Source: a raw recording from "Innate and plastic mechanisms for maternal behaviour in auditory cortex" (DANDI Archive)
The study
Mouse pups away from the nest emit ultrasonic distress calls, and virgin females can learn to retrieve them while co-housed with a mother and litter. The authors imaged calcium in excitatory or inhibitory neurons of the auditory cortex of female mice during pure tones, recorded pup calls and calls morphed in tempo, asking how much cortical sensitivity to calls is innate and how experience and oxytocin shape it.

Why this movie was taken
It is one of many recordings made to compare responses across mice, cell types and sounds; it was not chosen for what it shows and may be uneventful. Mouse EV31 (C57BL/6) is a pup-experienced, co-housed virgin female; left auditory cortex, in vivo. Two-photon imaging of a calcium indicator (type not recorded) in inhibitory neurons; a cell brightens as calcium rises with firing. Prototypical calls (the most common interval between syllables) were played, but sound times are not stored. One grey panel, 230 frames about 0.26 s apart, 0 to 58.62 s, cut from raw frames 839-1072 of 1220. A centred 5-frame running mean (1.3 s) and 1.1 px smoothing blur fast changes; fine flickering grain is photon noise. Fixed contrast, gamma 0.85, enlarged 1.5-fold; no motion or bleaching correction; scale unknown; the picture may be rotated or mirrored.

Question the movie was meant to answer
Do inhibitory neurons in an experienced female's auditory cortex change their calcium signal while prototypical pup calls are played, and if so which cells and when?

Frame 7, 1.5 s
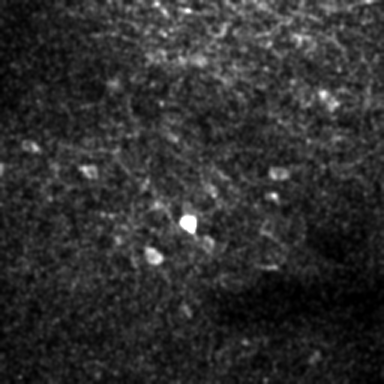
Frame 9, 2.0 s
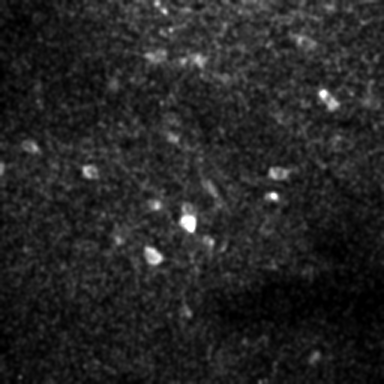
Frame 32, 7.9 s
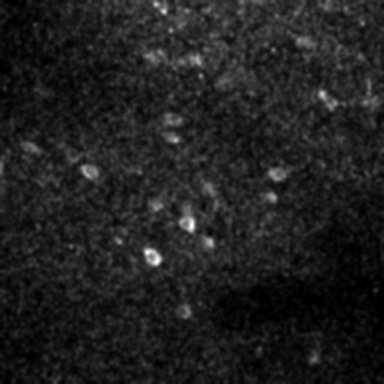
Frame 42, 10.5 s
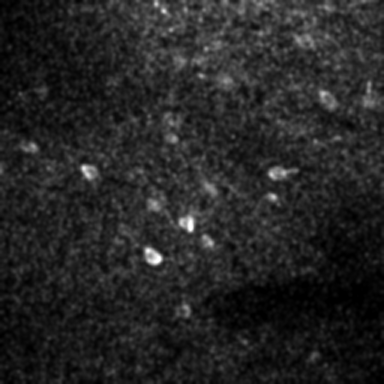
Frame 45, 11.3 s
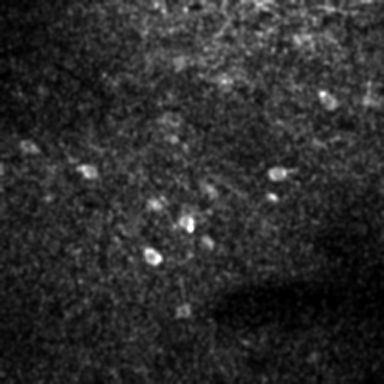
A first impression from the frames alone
Similar neuropil volleys recruit different sets of somata. The frames show four diffuse neuropil peaks (about 1.0, 11.3, 31.7 and 41.7 s). The large central-cluster soma reaches the display ceiling only with the first. The ring-shaped soma barely changes at the first but nearly doubles at the third, when the small cell beside it also saturates. The elongated cell brightens around all four. Inference: a common input or state drives the neurites each time while somatic spiking is gated by each cell's state or history, so the neuropil signal is a poor stand-in for which interneurons fire. Depth changes could mimic part of this, but the saturation of a single central cell next to a steady neighbour, and the 31-34 s set in a fairly steady plane, are hard to explain by focus alone. The excerpt starts mid-recording, so 'first' does not mean novel.

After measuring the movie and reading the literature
Regularly timed neurite flashes, uneven cell-body responses
In one experienced female mouse's hearing cortex, the fine processes of inhibitory neurons lit up together four times on a regular 10-second beat, probably when calls were played, while only 3 to 7 of 19 cell bodies clearly joined each time, a few of them repeatedly.

What cannot be tested comes first: sound times, call order and arousal are not stored, so the cause of the uneven cell-body responses stays open.

What is seen is this. Fine processes of inhibitory neurons brighten across one field at 1.0, 11.0, 31.7 and 41.7 s, four of four as described and far above other fluctuations. The rise is large in neurite-rich tissue and small over the dark vessel, so it is not a light leak.

The timing is the useful addition. The peaks sit at one phase of a 40-frame, 10.24 s grid. I chose that grid after seeing this movie, but tested in another mouse, EV44, its five most prominent neuropil peaks all fall at the same phase. Four other movies show no significant locking, and two of six slots here are empty. I infer call-evoked volleys, at about 0.85.

Cell bodies follow the volleys: 3, 6, 6 and 7 of 19 join, against 1 and 0 of 19 at the empty slots, and 16 strong cell-volley pairs against 5.6 by chance. They do so unevenly. The central soma responds 0.90, 0.35, 0.07 and 0.17 dF/F, the right-hand soma 0.03, 0.44, 1.15 and 0.60. Yet 'different sets' is too strong: the small cell joins all four volleys and the right-hand cell three, whatever neuropil factor is used; seven cells join none, ten join one or two. A stricter test finds no cell in its top decile at all three later volleys, so even this core is modest.

Focus weakens the first contrast. At volley 1 the field is 1 px aside and a fixed structure is dim, the baseline is a single rising frame, and removing a focus proxy lifts the right-hand cell from quantile 0.60 to 0.78. Volleys 2 to 4 carry the argument, though their planes are not perfectly matched.

A three-call cycle would fit the neuropil sizes, and three calls are named, but the match has a one in six chance, EV44 does not share it, and putative same-call volleys do not recruit more similar somata. Ordinary variability or adaptation is likelier. Gating by state or history is untested.

Averaging smears onsets and clipping compresses peaks; neither creates volleys. Excerpting hides about 24 trials.

The nearest opened paper finds neuropil more reliable than neighbouring somata in visual cortex, and auditory cortex is described as using differing ensembles for repeats of a sound. The source paper could not be opened. What remains new is only the case: inhibitory neurons, pup calls, one field.

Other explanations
1) Call identity sets neuropil size (about 0.3) and soma set (about 0.15). For: three calls named in the session; six slots run strong, medium, none, strong, medium, none, same rank order in both cycles, a match with chance 1/6. Against: EV44 rank orders do not match across cycles; putative same-call soma vectors correlate less (1-3 -0.01, 2-4 -0.18) than most different-call pairs (1-2 0.26, 1-4 -0.04, 2-3 0.38, 3-4 0.39).
2) Trial-to-trial variability or adaptation of somata (about 0.65 as a contributor). For: weak soma-vector correlations (-0.18 to 0.39); central cell falls across volleys 1-3. Against: only four volleys, about trials 21-26 of 30; noise in small ROIs lowers correlations too.
3) Depth or lateral shift (sole cause about 0.1; contributes at volley 1 about 0.4). For: volley 1 lies 1.0 px off in x with a fixed T-shaped structure dim (131 versus 242-320), and volleys 2 and 3 are not perfectly matched either (242 versus 320; x 0.0 versus 0.5); no frames share the volley-1 offset; a focus proxy explains 25-50% of trace variance outside volleys. After regression the R-cell at volley 1 moves from quantile 0.60 to 0.78 and elongated to 0.93, so the contrast there shrinks. Against: counts remain 4, 7, 6, 5 of 19 versus 1 and 0 at empty slots; central residuals 484/221/14/75 and R-cell 37/168/366/254.
4) Spontaneous soma events coinciding with volleys (sole cause 0.05; some single-cell joins probably are). Against: 16 versus 5.6 pairs, none of 5,000 shifts as high; empty slots. For: large off-volley events exist.
5) Light leak, splice, display scaling: rejected; saturation only hides the largest sizes.

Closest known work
Nearest: PMC5519560 (passages opened). Same: neuropil stimulus responses far more reliable than neighbouring somata (Fano factors 1.4-2.4 versus 15-23 at 100 and 40% contrast). Differs: visual cortex, putative excitatory cells, gratings. Left as new: only the case, inhibitory neurites and somata during pup calls, one field, four volleys.
PMC12685297 (passages opened): repeats of one sound activate differing ensembles in auditory cortex. Differs: tones, target cells presumed mostly excitatory; no neuropil comparison in the passages read.
PMC8387235 (passages opened): pup-call responses in auditory cortex by units and photometry; not interneuron-resolved in the passages read.
PMC6175855 (abstract only): glomerular neuropil tracks input while fewer neurons respond; olfactory bulb.

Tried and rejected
Light leak or splice. Fine-scale neuropil maps as call fingerprints: high-pass correlation 0.31 for 1 vs 3 but 0.03 for 2 vs 4, and -0.54 for a control pair with a shared baseline, uninformative. Offset-matched frames: 0 for volley 1, 9 for volley 4. Period scan: 38-39 frames in the main movie, 40-41 in EV44, 40 in EV31 morph. Grid locking not significant in EV31 calls, EV31 morph, NV28, EV104; sounds and motion differ, so not proof of absence. Soma call code: putative same-call pairs no more alike than others.
Could processing make it? The 5-frame mean and blur smear onsets by about 0.5 s but cannot create volleys or choose cells; display clipping compresses peaks; the excerpt cuts off volley 1's baseline and hides the other 24 or so trials, so 'first only' cannot be claimed for the central cell.

